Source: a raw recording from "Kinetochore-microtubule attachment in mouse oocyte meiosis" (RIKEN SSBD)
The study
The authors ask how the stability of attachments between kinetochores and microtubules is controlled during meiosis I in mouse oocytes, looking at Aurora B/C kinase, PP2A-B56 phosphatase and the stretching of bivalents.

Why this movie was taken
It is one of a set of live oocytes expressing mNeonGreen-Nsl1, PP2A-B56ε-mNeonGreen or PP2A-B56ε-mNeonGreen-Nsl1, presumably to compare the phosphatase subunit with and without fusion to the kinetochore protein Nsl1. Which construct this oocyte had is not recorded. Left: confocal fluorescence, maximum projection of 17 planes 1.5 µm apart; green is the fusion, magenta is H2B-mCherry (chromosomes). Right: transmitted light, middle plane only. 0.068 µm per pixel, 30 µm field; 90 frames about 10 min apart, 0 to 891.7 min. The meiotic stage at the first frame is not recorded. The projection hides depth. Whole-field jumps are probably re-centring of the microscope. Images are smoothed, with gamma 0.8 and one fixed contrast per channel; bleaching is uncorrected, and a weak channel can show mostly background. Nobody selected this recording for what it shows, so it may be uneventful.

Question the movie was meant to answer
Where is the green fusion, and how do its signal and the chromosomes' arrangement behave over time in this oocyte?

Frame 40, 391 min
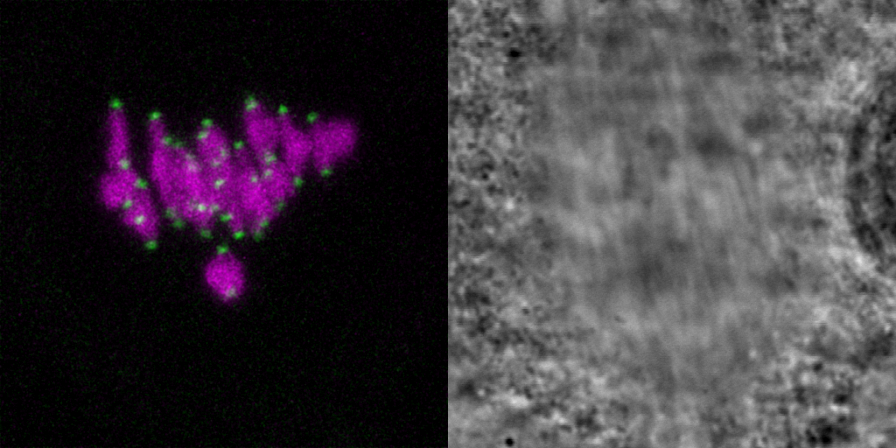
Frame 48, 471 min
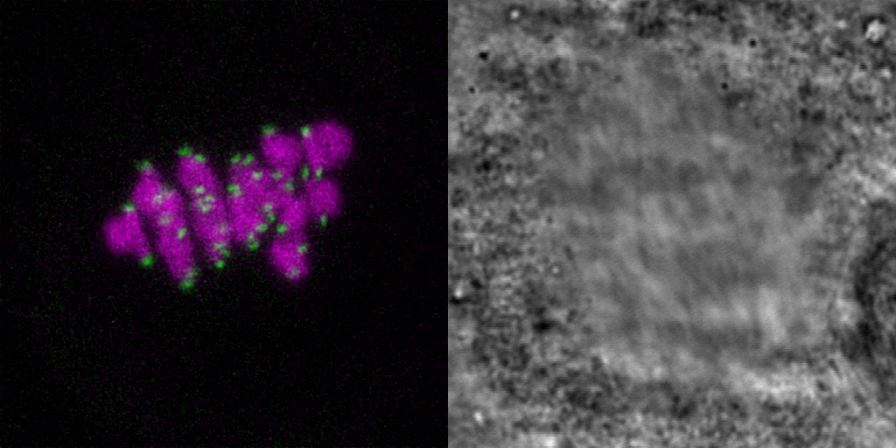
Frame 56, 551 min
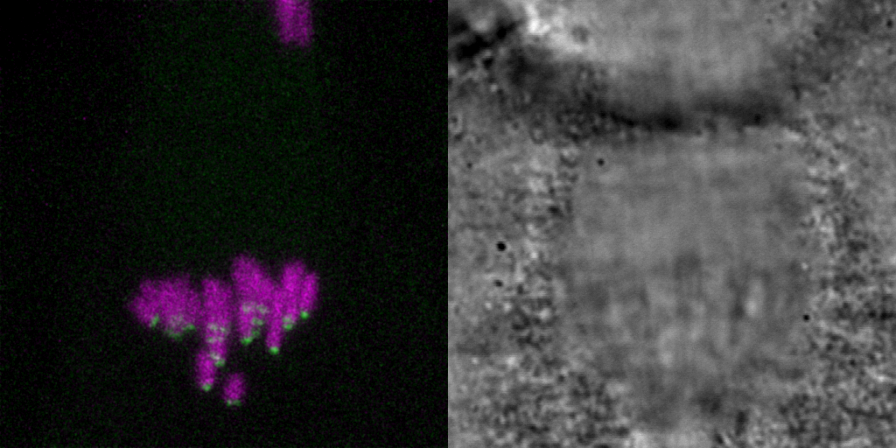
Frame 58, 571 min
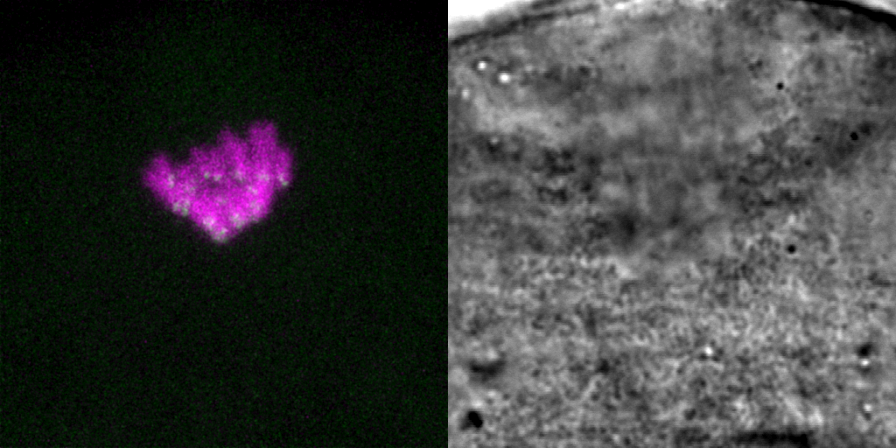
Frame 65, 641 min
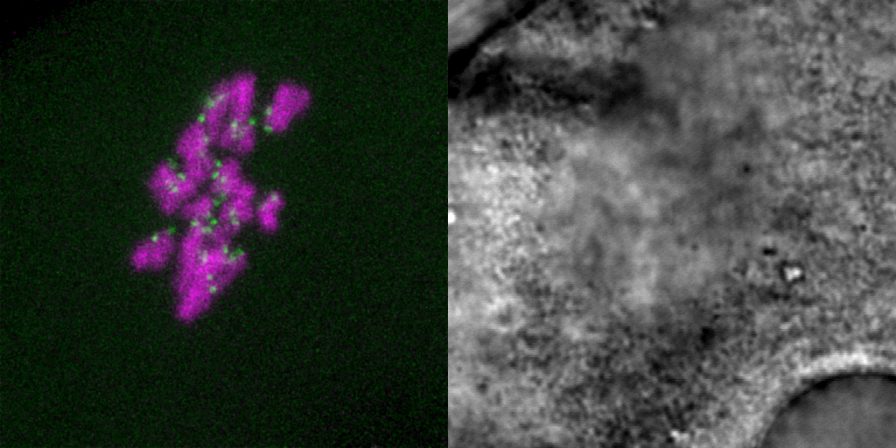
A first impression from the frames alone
A staggered plate snaps into one tight layer just before anaphase. Seen: at 401-501 min many columns along the spindle carry foci at mid-length, as if bivalents lay in two overlapping tiers. By 531 min the plate is clearly thinner along the spindle and most foci form two poleward rows; homologues have parted by 551 min. Hours of loose alignment thus end within a few frames, right before anaphase. Inference: either a late, collective stabilisation of attachments aligns the set, or alignment and anaphase share a trigger such as falling CDK1 or Aurora activity. A tilt could thin the plate in projection but would not easily sort foci into two rows.

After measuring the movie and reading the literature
Chromosome plate looks tighter just before anaphase
In one mouse egg cell the paired chromosomes look staggered and then line up into one thin layer 10-20 minutes before they separate, but this flat view cannot tell real tightening from a turn of the spindle, and neither of the two comparable sister cells shows the same link to separation.

In meiosis I each of 20 bivalents should lie across the spindle equator, its homologous kinetochores facing opposite poles. The first reader saw staggered bivalents snap into one layer just before anaphase. In this one oocyte the picture is right. Between frames 52 and 54 (511-531 min) the projected plate thins from 8.7 to 6.0 um and the scatter of kinetochore foci within each row halves. The step holds for 8 of 8 threshold and axis settings, and homologues are apart by frame 56. The plate had not been steadily loose, however: it was about 7 um thick at frames 35-37, loosened while a bivalent sat off it, was 7.3 um at frame 48, and loosened again.

What the movie cannot say is whether this happened in three dimensions. The test needed is the 3D position of each bivalent, and only projections exist. The reader thought tilt could not sort foci into two rows; simulation shows that a single layer seen 25-35 degrees off its edge loses its two rows and regains them when turned edge-on. The clear spindle zone lengthens at frame 53, as a turn would give. But that proxy failed elsewhere: it does not track foci scatter over the main metaphase (rho -0.14), in L7 (rho 0.03) or in L5 (rho -0.17). In-plane turning does not track tightness in L7 either, and runs the other way in L5. The spread at frame 51 also exceeds what a tight tilted layer usually gives (P 0.006 at 35 degrees), and published anaphase elongation could lengthen the zone (PMC6168559). I therefore treat tilt and real residual congression as about equally likely main causes.

A special link to anaphase has little support: 0 of 2 testable sister oocytes repeat it. L5 separates its homologues with 0 of the 9 preceding frames two-rowed. L7 is two-rowed in 14 of 34 frames, losing and regaining the order four times, and does not separate by its last frame. L12 narrows before anaphase with a bivalent still off the plate, but its green is too weak to test rows. Constructs are not recorded and may differ, so this speaks only for these three oocytes. Attachment, CDK1 and Aurora are unmeasured, so the proposed causes are untested.

Late tightening is known: dispersion along the spindle falls by 15 min before anaphase in control oocytes, and full congression often comes only in the last hour (PMC6416240). Only the apparent speed in one oocyte remains. The source paper was not readable beyond its abstract.

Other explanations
1. Real late congression of staggered bivalents as the main cause, about 45%. For: excess spot SD; off-plate bivalent near frames 38-43; dispersion falls before anaphase in published controls; failure of the tilt proxy. Against: thickness is non-monotonic in this oocyte.
2. Collective snap driven by attachment stabilisation or a trigger shared with anaphase, about 6%. For: the timing and speed in this one oocyte. Against: L5 separates without it, L7 two-rows without separating. Attachment, CDK1 and Aurora are untested here.
3. Early anaphase stretching. Likely contributes to frame 55 (row separation up), but does not explain thinning at frames 53-54.
4. Display, bleaching, focus or spliced frames, <3%. Foci 42-49 and H2B median 108-127 over frames 49-55, slightly higher at frame 54 as overlap would give; robust to threshold.
Projection itself is not an excluded artefact: see tilt.

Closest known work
Nearest, PMC6416240 (opened, passages): chromosome dispersion along the inter-polar axis in mouse oocytes at 5.5 h after GVBD and 15 min before anaphase; controls continue to align, cyclin B1-depleted ones fail to reduce dispersion; chromosomes often do not fully congress until 1 h before anaphase. Same: late tightening before anaphase. Differs: two time points. Left as new: only the apparent speed, about 20 min, in one oocyte and in projection.
PMC6168559 (opened, passages): spindle elongates in the first 12 min of anaphase I; only spindles that stayed horizontal were measured. Same: peri-anaphase lengthening, orientation as confound. Differs: no plate thickness.
PMC12214816 (opened, passages): gradual stabilisation of attachments to late metaphase; no final collapse in the passages read.
PMC12457643 (opened, passages): alignment scored by PCA of 3D positions of 20 chromosomes, the measure that would settle this; no such time course in the passages read.
PMC6680117 (abstract only): 3D chromosome dynamics in MII, not MI.

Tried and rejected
- Tilt as the leading explanation (about 60% in my first version): lowered after its proxy failed in L7, L5 and over the whole main metaphase. The proxy is one middle plane, often cut by the field edge, so this weakens tilt without excluding it.
- L7 cycling read as pure spindle swinging: in-plane turn does not predict change of scatter.
- Centre-versus-edge thickness as a lens test for tilt: excess at the centre at frames 44-47 (8.9-9.5 vs 4.8-5.7), weak at frame 52 (7.6 vs 6.9); not decisive.
- Fibre coherence in transmitted light: 0.08-0.23 over frames 48-55, no clear step.
- Upper vs lower brightness as a depth cue: no consistent difference.
- L12 foci: 76-100 detections before anaphase, mostly noise; row statistics discarded.
- A last search for the source paper was refused, searches used up.

